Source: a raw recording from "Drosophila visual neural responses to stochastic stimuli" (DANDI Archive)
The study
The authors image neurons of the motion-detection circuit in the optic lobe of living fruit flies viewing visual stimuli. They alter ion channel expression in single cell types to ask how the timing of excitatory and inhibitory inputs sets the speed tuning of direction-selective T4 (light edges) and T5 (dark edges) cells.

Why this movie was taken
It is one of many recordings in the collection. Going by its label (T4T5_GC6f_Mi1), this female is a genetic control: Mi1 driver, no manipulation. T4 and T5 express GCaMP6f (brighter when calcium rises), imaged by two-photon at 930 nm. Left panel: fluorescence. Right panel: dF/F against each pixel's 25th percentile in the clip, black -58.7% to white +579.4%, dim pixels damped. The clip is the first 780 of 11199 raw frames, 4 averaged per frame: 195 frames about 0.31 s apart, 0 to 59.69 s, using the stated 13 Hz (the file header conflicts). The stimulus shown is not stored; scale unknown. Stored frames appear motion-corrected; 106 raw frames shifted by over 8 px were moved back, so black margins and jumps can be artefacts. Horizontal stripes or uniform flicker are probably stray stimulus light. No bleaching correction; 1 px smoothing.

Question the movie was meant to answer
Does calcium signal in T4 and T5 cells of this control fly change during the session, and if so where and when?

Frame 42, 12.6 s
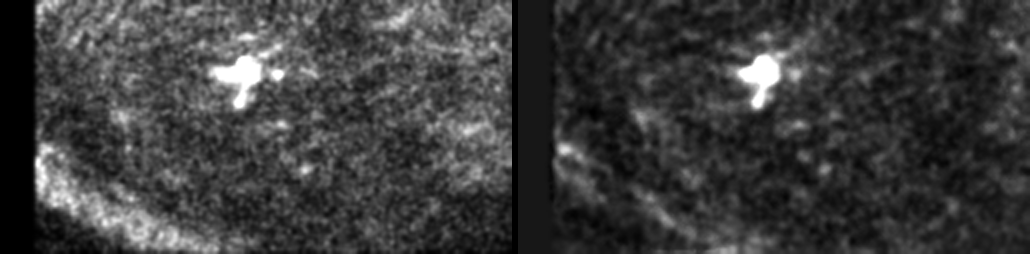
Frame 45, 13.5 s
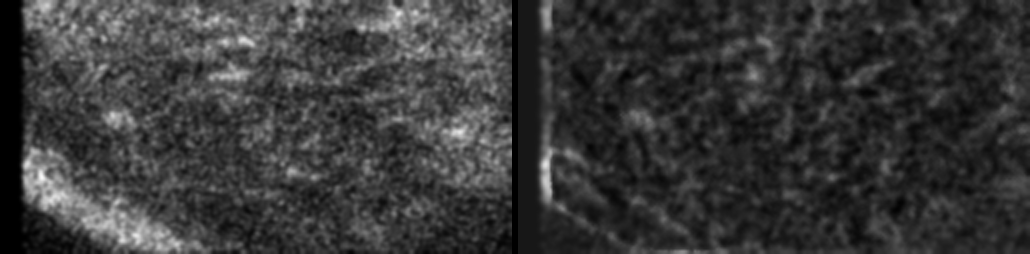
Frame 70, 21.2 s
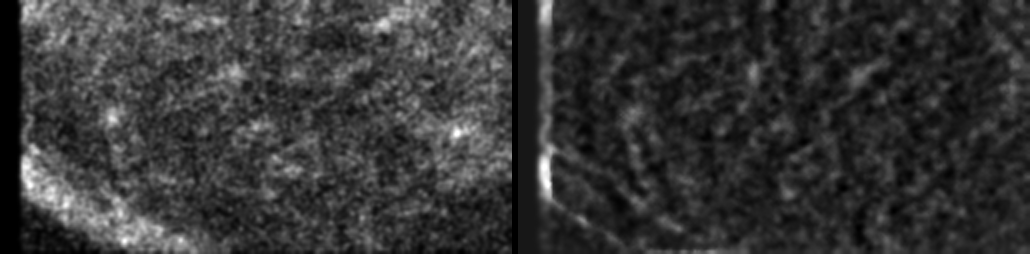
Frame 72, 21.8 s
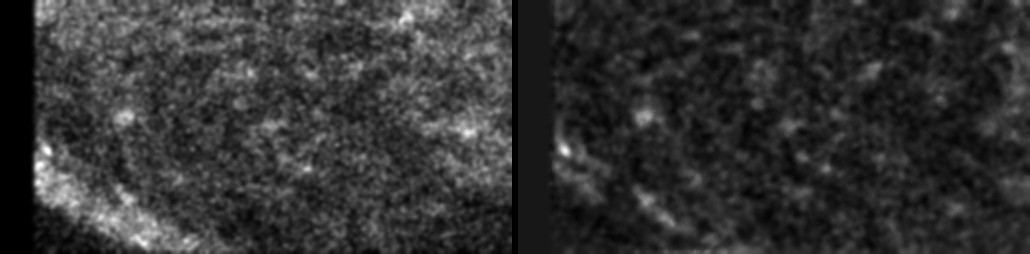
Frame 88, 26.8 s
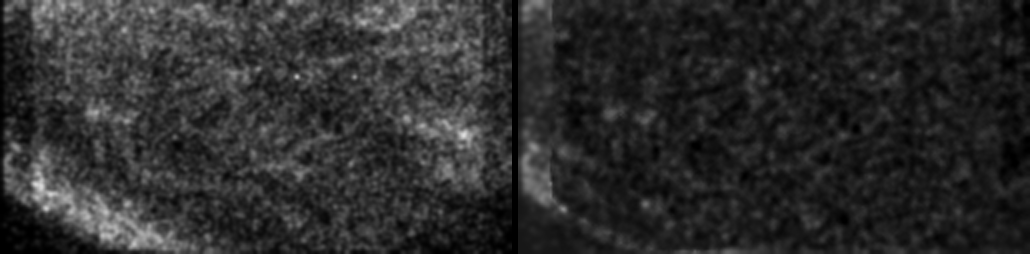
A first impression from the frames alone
The same varicosity fires during sweeps of opposite direction, each time with rising light. Seen: this site leads the 11.7 s burst, joins the end of the opposite 34.8 s burst, and fires again at 59.7 s, each time as the background rises. Known: single T4 cells are direction-selective, and cells of opposite preference end in different lobula plate layers. Inferred: the site may hold overlapping processes of opposite preference, a weakly selective process, or a dendritic region where null-direction motion still admits some calcium. In a control fly, this limits how well one region of interest can stand for one direction.

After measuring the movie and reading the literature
One bright spot answered two opposite light sweeps
In one fly's motion-detecting brain area, a bright spot lit up in two sweeps of light that were probably the same and once, more weakly and without its neighbour, in the one opposite sweep, which most likely reflects two overlapping nerve-cell branches or one imperfectly selective cell.

The key test, a second opposite sweep, cannot be run: this clip holds one, and the stimulus log is absent. The claim is one spot, in one of one opposite sweep, in one averaged frame.

T4 cells answer moving light edges in one preferred direction, and their terminals are layered by direction (established; PMC7069908). After re-registering the frames, a calcium wave climbs the image over frames 39-44 as light first rises, and another descends over 111-114 as it rises again. The waves occupy neighbouring bands. Of 1746 and 690 pixels above z 6, 28 answer both, 23 of them at the reader's spot. By spots, 2 of 18 first-sweep spots answer the reverse sweep: this one, and a weak one at the top edge. The spot fires at frames 39-40, 114 and 195; at 114 it reaches z 8.3 against a quiet maximum of 2.6.

Three things narrow the reader's account. The adjoining bouton and a thin process respond at 39, 40 and 195 but not at 114 (bouton +354, +200, +269, then -20 with sd 23). Frame 195 is probably the first direction again, two light cycles later with a matching footprint (r 0.71-0.86). And the opposite-direction peak sits 2-4 pixels from the first-direction peaks, against 0.5-1 pixel of registration error. That is less than the 10 pixels to the bouton, so the reader's own refutation is not met, but 'the same pixels' is not secure.

Together these favour two processes of opposite preference at or beside the spot. A single weakly selective cell should light spot and bouton in proportion. It remains possible, as does calcium confined to one varicosity. Cell number and identity are untested.

Spots answering both sweeps occur in all three other movies that could be measured: 39 of 46, 7 of 8 and 23 of 70. Their neighbours usually answer too: a silent neighbour was seen in 0 of 35, 0 of 5 and 3 of 21. So mixed spots are ordinary, but they do not reproduce this isolated form.

Data handling matters. Four raw frames are averaged, so the event lasts at most a few raw frames and sub-frame timing is lost. Bright frames are clipped at the display ceiling, so selectivity is underestimated. One optical section can merge processes, which is the favoured explanation, and a z shift is not excluded. The clip is 780 of 11199 frames.

The nearest opened paper, PMC13211874, already computes selectivity per pixel and measures null-direction responses. What is left as new is one unrepeated dissociation between neighbouring spots. The source paper could not be opened.

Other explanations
1. One weakly selective T4 terminal with a partial null-direction response (about 25%). FOR: nearly the same spot; weaker response (+282 against at least +372); timing fits the wave reaching y about 87; the second mixed spot (118,21) also responds weakly and on time (frame 111). AGAINST: B and P should scale with S, yet read -20 (sd 23) and +4 (sd 32); peak offset 2-4 px.

2. Calcium restricted to one varicosity of one cell (about 5%). FOR: dissociation of S from B and P. AGAINST: nothing shows that S, B and P are one cell; single event; peak offset.

3. Onset response or spontaneous event (about 5%). FOR: background light is rising at that time; spot-sized events do occur outside wave frames elsewhere in the clip (15 components, mostly in frames 82-88 and 151-154). AGAINST: none of these is at S; S fires when the wave reaches its height, not when light starts to rise (~109).

4. Registration, z motion or noise (about 5%). FOR: this part of the clip has sideways jumps. AGAINST: static structure correlates 0.97 at frame 114 with 0.5 px residual; z 8.3 after light removal. A z shift exposing another bouton is not excluded.

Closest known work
Nearest opened: PMC13211874. Two-photon GCaMP6f in T4/T5 axon terminals; DSI = (PD-ND)/PD per pixel from ON/OFF edges in four directions; pixels grouped by layer, clustered by position and timing; null-direction responses measured and increased by blocking C2/C3. Same: null-direction response treated as graded, pixel by pixel. Left as new: only that one spot answered an opposite sweep while its neighbour did not, in a single event.

Others:
- PMC5582866 (opened): graded direction selectivity per layer, (PD-ND)/(PD+ND); local flicker excites T4/T5. No spatially mixed spot in the passages read.
- PMC5047565 (opened): regions activated by different motion directions overlap in the lobula plate. Diagonal stimuli, region level.
- PMC7069908 (opened): review of layer-specific tuning and a possible voltage-to-calcium nonlinearity.
- PMC13096777 (abstract only): four T4 subtypes in every column, dendrites overlapping in a dense mesh.

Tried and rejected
- Positions in the stored frames: rejected because of ~16 px jumps; re-registered.
- Frame 195 as a third independent direction: unproven; fits a repeat of the first sweep.
- OFF event at frames 78-80 as another firing of S: its peaks lie beside S (160,82; 148,81) and S stays under z 5; it does reach z 5.8 in an ROI at 157,87.
- Overlap counts before removing global light: inflated by stray light and motion; repeated after subtraction.
- 'Isolated mixed spots are common in other flies': came out against (0 of 40 in the stable movies).
- rec_15983274 and rec_15982254: not usable for this measure.

